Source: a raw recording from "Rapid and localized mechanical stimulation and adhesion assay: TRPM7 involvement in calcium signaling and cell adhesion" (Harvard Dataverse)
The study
The authors built a device that briefly vibrates a soft gel beside a cell, and filmed calcium in human umbilical vein endothelial cells (HUVECs) on gels with different coatings or after TRPM7 or non-targeting siRNA.

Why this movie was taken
It is one of many single-field recordings collected to compare conditions; it was not chosen for what it shows. It belongs to the coating series: 20 kPa polyacrylamide, 5% of the normal fibronectin, no crosslinker ("FN" in the file name, read as the paper's Low Fn), no siRNA, 37 °C. Left: DIC. Right: same field, YPet/ECFP ratio of the Cameleon calcium sensor (higher = more calcium; log scale, blue <=1.5, cyan 2.0, green 2.7, yellow 3.7, red >=5). Brightness follows sensor fluorescence; colour in dim areas is unreliable. 40x widefield, about 0.4 µm per pixel (inferred). 20 unevenly spaced frames over 467 s: every 30 s to 150 s, then from 249 s every 5-10 s, and every 30 s after 317 s. One stimulus falls in the unfilmed gap between frames 6 and 7: per the paper, a glass probe set on the gel 6 µm from the cell edge was vibrated (about 207 Hz) and lifted. Its position is not logged. No bleach or drift correction.

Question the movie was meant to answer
Does the calcium ratio in the cell differ before and after the stimulus and, if so, where and for how long?

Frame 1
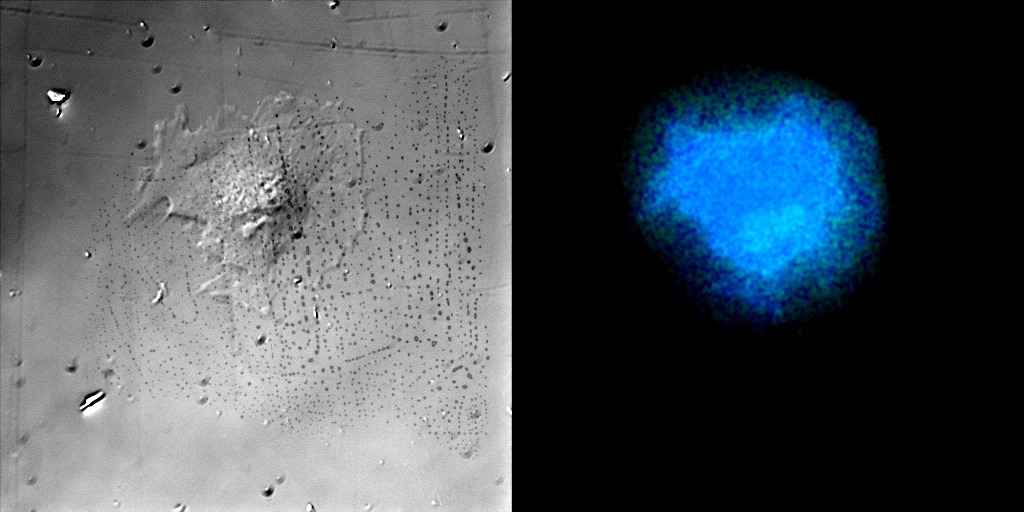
A single human endothelial cell is resting on a soft gel carrying little fibronectin, so its integrins have few ligands through which to grip and feel the substrate. Endothelial cells normally keep cytosolic calcium near 100 nM by pumping it out across the plasma membrane and into the ER. Force can raise it by opening channels such as TRPM7, often followed by IP3-driven release from the ER. The Cameleon sensor reports this because calcium-bound calmodulin folds onto its partner peptide, bringing ECFP and YPet closer and raising FRET. The experiment asks whether vibrating the gel, rather than touching the cell, triggers such a signal through the adhesions.

Before stimulation, the cell is at low, resting calcium: the ratio is near the bottom of the scale and almost uniform across the well-lit body. A patch beside the granular cell centre reads slightly higher; this could be a real local difference, or the sensor behaving differently in or near the nucleus, and one frame cannot decide. The dim rim is too weak to interpret. Despite the sparse ligand, the cell has attached and spread, with thin, irregular lamellae and retraction-like fibres around a thick, organelle-rich centre, so it has some adhesions through which gel movement could reach it.

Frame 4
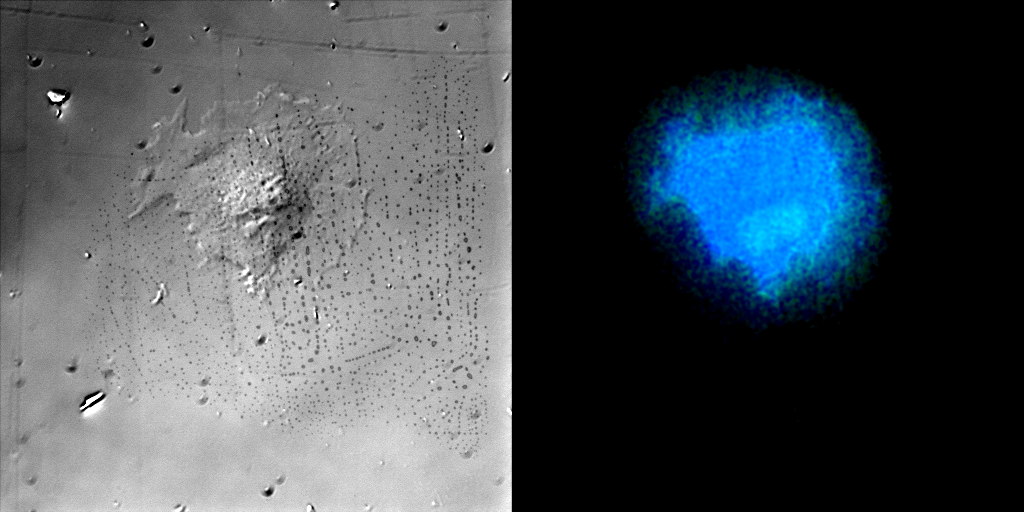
The cell pulls in part of its margin while its calcium stays at rest, so its shape is already changing before any stimulus. On the side below the granular centre, the thin lamella and its trailing fibres withdraw by roughly 6-8 µm, mostly after the first 30 s. By 90 s of real time (the label assumes even spacing) a lumpy, thicker edge has replaced them, and the sensor outline there narrows to a better-lit tip, as expected if cytoplasm is gathering into a thicker layer. On the opposite side the thin lamella creeps outward by about 4 µm, so the cell is withdrawing at one end and extending at the other, as at the start of migration, rather than rounding up. Probably actomyosin tension is winning over weak integrin attachments at the failing end while actin assembly pushes the other; none of these is labelled here.

The ratio across the body stays flat near 1.8, so this reshaping occurs without a detectable calcium rise, though brief transients between frames could be missed. The slightly higher patch persists in place, which favours a stable regional difference, perhaps nuclear, over a passing calcium signal.

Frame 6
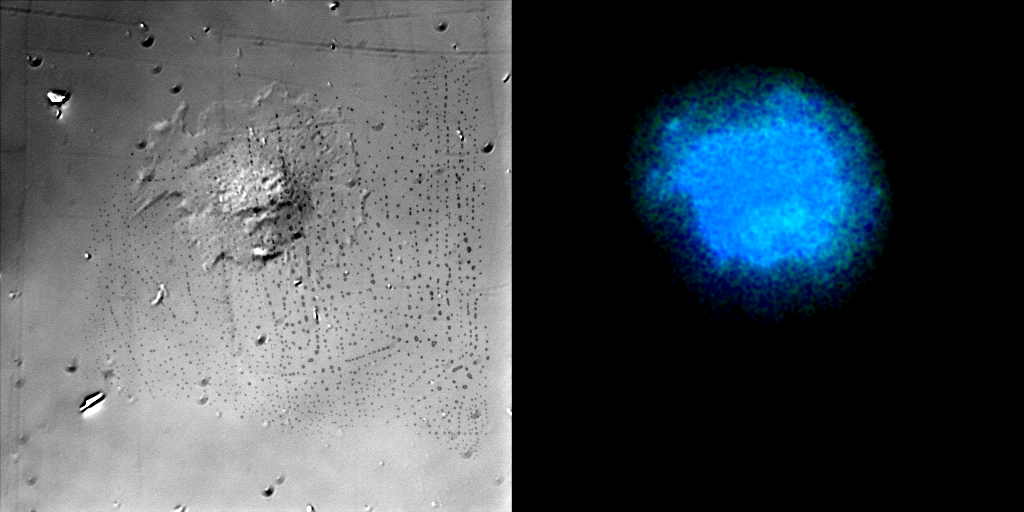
The cell finishes pulling in the failing side below its granular centre, then largely stops. The lumpy projection is gone by 120 s of real time, drawn back by roughly 10-12 µm in 30 s into a thick, folded edge against the cell body, and the pointed tip in the sensor outline disappears with it; since the start this side has lost about 18 µm. Over the next 30 s that edge only broadens slightly. Fast withdrawal followed by a near halt suggests that the last weak attachments let go and the tensed cortex recoiled, until the remaining adhesions could balance the pull. Active actomyosin contraction could look the same, and this movie labels neither. The opposite lamella keeps creeping outward by another 1-2 µm and the other sides stay spread.

Calcium remains at rest through both the withdrawal and the pause, with no rise seen at the retracting edge. The slightly higher patch keeps roughly its place while the nearby margin moves, further favouring a stable regional difference. This moving edge is part of the pre-stimulus baseline.

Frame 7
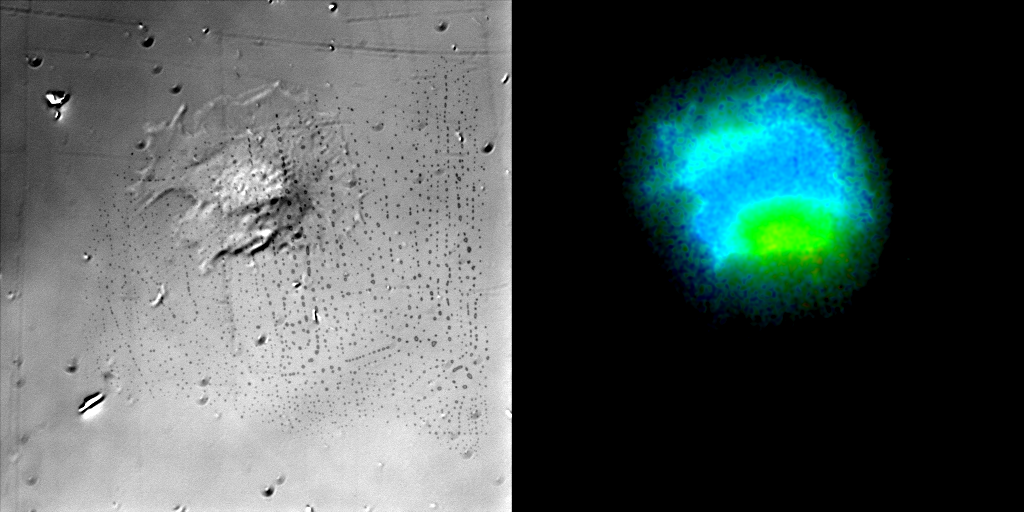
The cell now has raised calcium, strongest on one side, in the first view after the stimulus (249 s of real time). Between the granular centre and the retracted edge the ratio rises from about 1.8 to 2.9-3.1. A weaker band, near 2.0-2.1, appears on the opposite side, while the centre rises only to about 1.85. The far third of the cell gains about a quarter of what the near third gains; an earlier study with a similar rig would class this as a local response, and found that such signals need entry through stretch-activated channels, with ER release needed to make them cell-wide (PMC3203865).

The steep differences fit local entry outpacing diffusion and pumping, though neither channels nor stores are shown. The hot region overlaps the earlier higher patch but covers about 500-700 µm², against 230-350 µm² for the patch, so nuclear sensor behaviour alone is unlikely. The probe's position is not logged, but that study set its probe below the cell in the image, and sister recordings with a response also light up first on that side, as here. Proximity to the probe is therefore the likely reason for the side.

The retracted edge is now a sharper, tighter fold a few micrometres further in, and the thin margin next to it, in place until the gap, has also withdrawn; contraction would explain both, but the fold was already moving. The gap hides onset and peak. A spontaneous rise remains possible, but all six earlier images were flat.

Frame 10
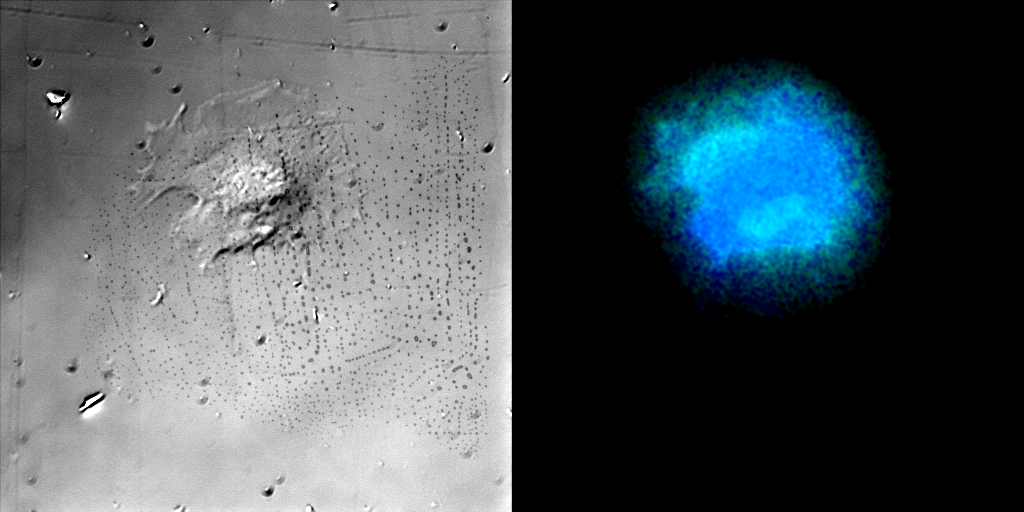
The cell clears most of its calcium within about 18 s of the first view (the labels stretch this fast-sampled phase). The signal first spreads. As the peak beside the retracted edge eases from 2.9 to 2.6, the neighbouring corner and part of the strip toward the granular centre rise to about 2.1, consistent with diffusion outward or brief regenerative ER release. Over the next 6 s the whole area falls steeply to about 2.1, last of all at one end of the edge, and 7 s later it is at about 1.85-1.9.

Entry or release has therefore probably weakened enough for SERCA and plasma-membrane pumps to win; neither is shown. Bleaching would not produce such a fast, regional fall. This makes the rise a transient rather than lasting leakage from membrane damage.

The small patch beside the centre reappears as calcium falls, supporting a stable, perhaps nuclear, offset beneath the larger response. The opposite band fades more slowly and remains slightly raised, near 1.9. The folded edge loosens a little, perhaps as contraction eases, but the cell shows no new large retraction.

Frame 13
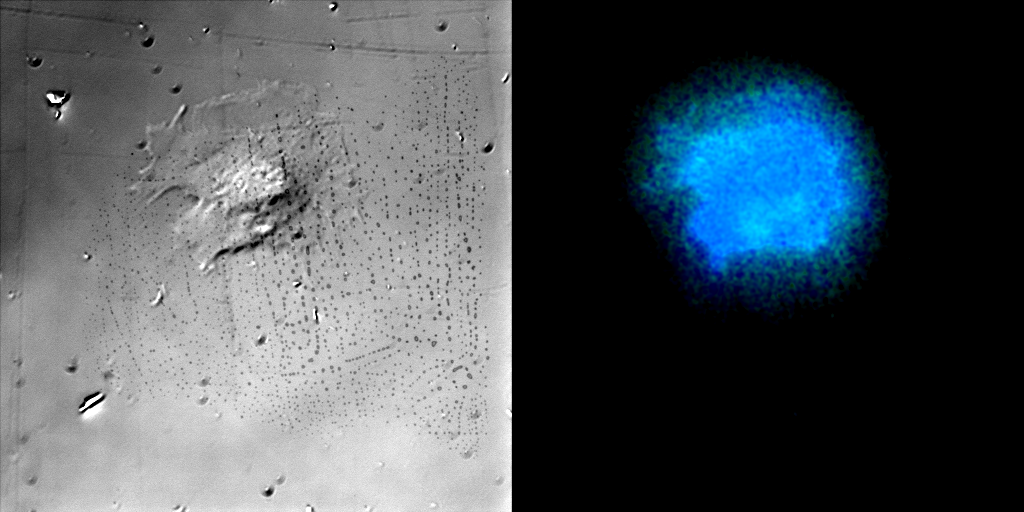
The cell brings the calcium left from its first signal close to rest, so that signal looks largely over in the body. The slow band opposite the folded edge starts near 1.9 and needs another 20-30 s to reach about 1.8, and its end on the flank beside the granular centre is the last part to settle. This slow tail fits pumps removing a small excess, with diffusion evening out the rest. The band's lag behind the main hot region could reflect local differences in pumping or buffering, or longer-lasting release there; the ratio cannot separate these.

The patch beside the centre stays slightly higher, as before the stimulus, which strengthens the case for a stable offset. A faint strip along the folded edge comes and goes, too weak to count as a second release.

The folded edge becomes smoother and less beaded, probably as cortical tension eases, but the cell does not respread there. Calcium thus recovers before shape does.

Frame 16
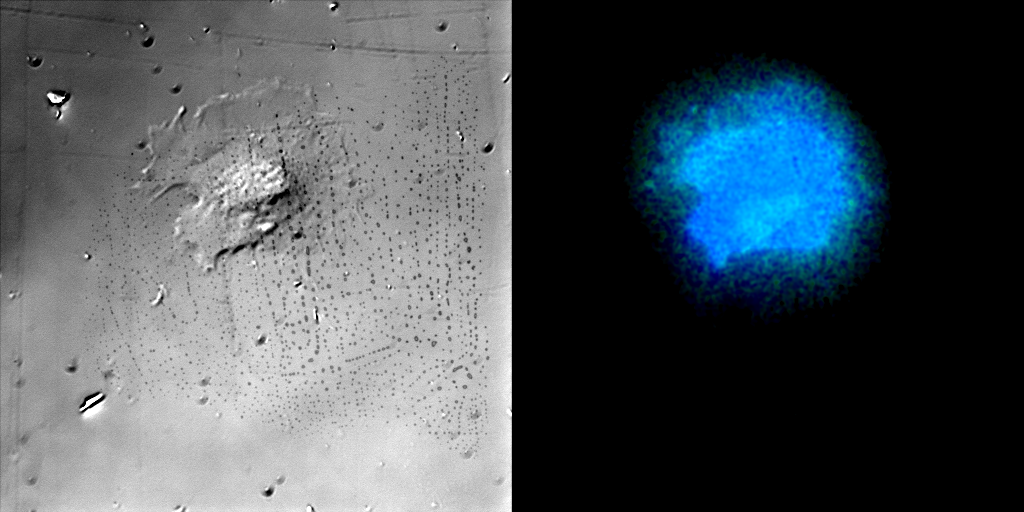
The cell fires a second, confined calcium signal that is over within about 40 s. It arises on the flank beside the granular centre, where the body narrows into a thin lamella, away from the main hot region but at the end of the slow band that settled last. There the ratio rises by about 10% within one 10 s step, from about 1.8 to 1.95-2.0 in well-lit cytoplasm, holds through the next image, and is gone after a 30 s gap. The dimmer lamella beyond reads up to about 2.1, but its exact value is less reliable. Holding in one place for two images, including well-lit cytoplasm, argues against noise.

Local entry or ER release that does not spread through the resting body fits best. It could be a delayed effect of the stimulus, a spontaneous event, or a response to local edge tension.

The lower flank meanwhile develops a sharper, scalloped margin, perhaps by ruffling or thickening, though a focus shift could contribute. This begins after the calcium rise starts, but on a neighbouring stretch, so no causal link is shown. The stable patch persists.

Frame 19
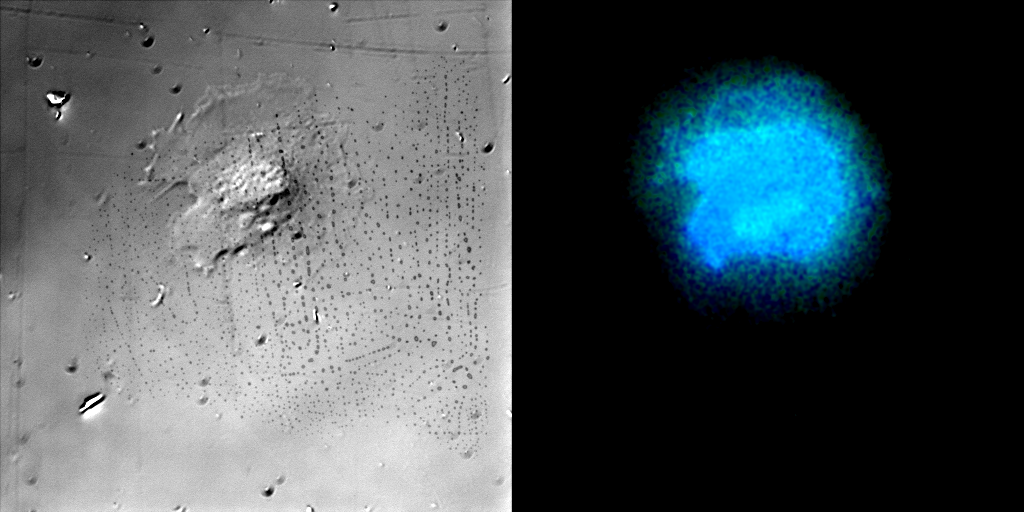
The cell fires a third and larger calcium signal, then clears most of it before the next image 30 s later. It is at rest 30 s beforehand. The ratio then reaches about 3 in the lamella on the side opposite the folded edge, grading through 2.0-2.3 across the body to near rest at the lower tip. This gradient points to entry or ER release centred in that lamella, with calcium diffusing or propagating inward; its direction of travel was not filmed. By the last image the body is back near 1.9, still slightly raised, so pumps are again winning.

The peak rivals the first recorded response but comes at another site over 150 s later, so the cell can fire repeatedly from different places, perhaps through IP3-driven oscillation. It fills only one image, so a baseline transient could have fallen between images; yet it leaves a clear residue 30 s later, and none of the six baseline images shows one. Two of three other low-fibronectin cells also fired a second rise minutes after stimulation and none before it, so a delayed effect of the stimulus is plausible but unproven.

The active lamella is also the advancing one: one stretch of its edge moves out by some 6-7 µm across these three images. Calcium pulses driven by IP3 receptors and TRPM7 are described near leading edges (PMC4421034), but which came first here was not resolved. The neighbouring fibres on the flank begin to withdraw, while the scalloped lower flank softens, by flattening or focus shift.

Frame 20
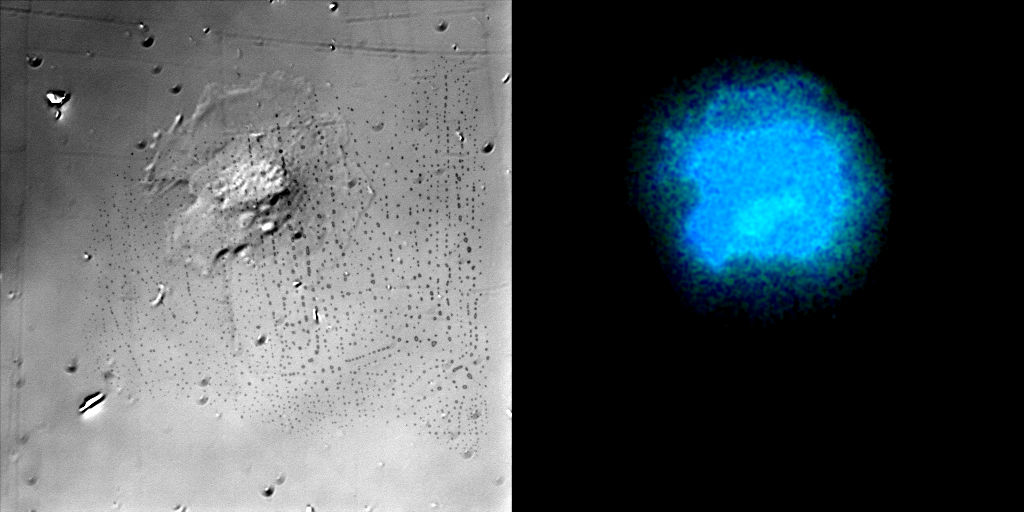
The cell lets most of the remaining gradient from its third calcium signal even out over this last 30 s. The excess on the side of the active lamella fades from about 1.88 to 1.83, so the body is again almost even. It has not quite returned to its earlier level: the ratio is about 0.05 higher than before this signal nearly everywhere, including places the signal hardly reached. Diffusion and pumps clearing a small remainder would fit, but so would slow sensor drift, since bleaching is uncorrected. No fourth signal is seen. The patch beside the centre stays near 1.95, about 0.1 above its surroundings. Having outlasted all three signals, it is most likely a fixed offset, perhaps nuclear.

The cell keeps shifting its footprint. The lamella that fired last extends slightly further, the fibres on the neighbouring flank withdraw by about another 3 µm, and a continuous thin rim reappears on the side where the margin had been lost across the gap. That rim suggests partial respreading, though better focus may sharpen it.

For the movie's question, calcium was clearly raised after the stimulus, first beside the retracted edge and back near rest within about 40 s of the first view. Two later signals arose elsewhere. The first signal's side and the flat baseline favour the stimulus as its cause, but the unfilmed onset and unlogged probe keep this open, and the late ones may be spontaneous.

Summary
An endothelial cell keeps cytosolic calcium low by pumping it out and into the ER, so entry or release shows as a temporary rise in Cameleon ratio. Times here are real times from the recording; mid-movie labels differ. Over 0-150 s this cell stayed near 1.8 while withdrawing one lamella by about 18 µm, probably as tension overcame weak adhesions on sparse fibronectin, and advancing the opposite one by about 5 µm.

At 249 s, the first view after the stimulus, the ratio reached 2.9-3.1 between the granular centre and the retracted edge, with a weaker band opposite. Most of the signal cleared by 267 s and nearly all by about 290 s, as expected if pumps overtook a fading source. A small flank signal (about 2.0) followed at 307-317 s. At 407 s the lamella opposite the retracted edge reached about 3; the signal had mostly cleared by 437 s. The cell ended near 1.85, slightly above its starting level. The channels, pumps and contractile machinery are inferred, not labelled.

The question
Partly answered. Calcium clearly differs before and after: all six pre-stimulus images (0-150 s) are at rest, whereas the first afterwards (249 s; label 147 s) is raised, mainly between the centre and the retracted edge and weakly opposite. By 267 s (label 221 s) most has cleared, and by 287-297 s it is nearly gone, so the filmed decline lasts about 40 s. The far third of the cell gains only about a quarter of what the near third does, a local response by the criterion of an earlier study (PMC3203865). That study placed its probe on the matching side of the image, and the four sister recordings opened here that responded also rise first there, so the stimulus is the likely cause. True onset, peak and duration fall partly in the unfilmed gap. Later signals (307-317 s on the flank, 407 s in the opposite lamella) show that calcium can also rise long after the stimulus. With sparse sampling, no logged probe position and no unstimulated control in this movie, causation remains open, most of all for these late signals.

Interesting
1. The cell signals from three sites in turn, the last rivalling the first. This could reflect IP3-driven activity or separate local entry events. Two of three other low-fibronectin recordings also show a late second rise, and the five sister recordings opened show no comparable one in their 30 pre-stimulus images. I am confident the sites differ, but not of the mechanism or of a delayed effect of the stimulus. Film unstimulated cells at 1-2 s intervals, then block IP3 receptors or remove external calcium.

2. The cell shifts its footprint: as one side retracts, the opposite margin advances about 8-12 µm by the end, partly before the stimulus and in places again around the third signal, which is centred on that side. This may be the start of migration, with calcium active in the advancing lamella. I am confident of the advance, since particles on the gel drift only about 1 µm and the opposite way, but not of a link to calcium. Track edges and calcium for an hour, with actin and adhesion markers.

3. A patch beside the centre stays about 0.1 higher through rest and recovery, probably as a nuclear or other sensor offset; its 230-350 µm² would suit a nucleus. I am confident it persists, less so of its cause. Add a nuclear dye and calibrate the sensor with ionophore at minimum and maximum calcium.

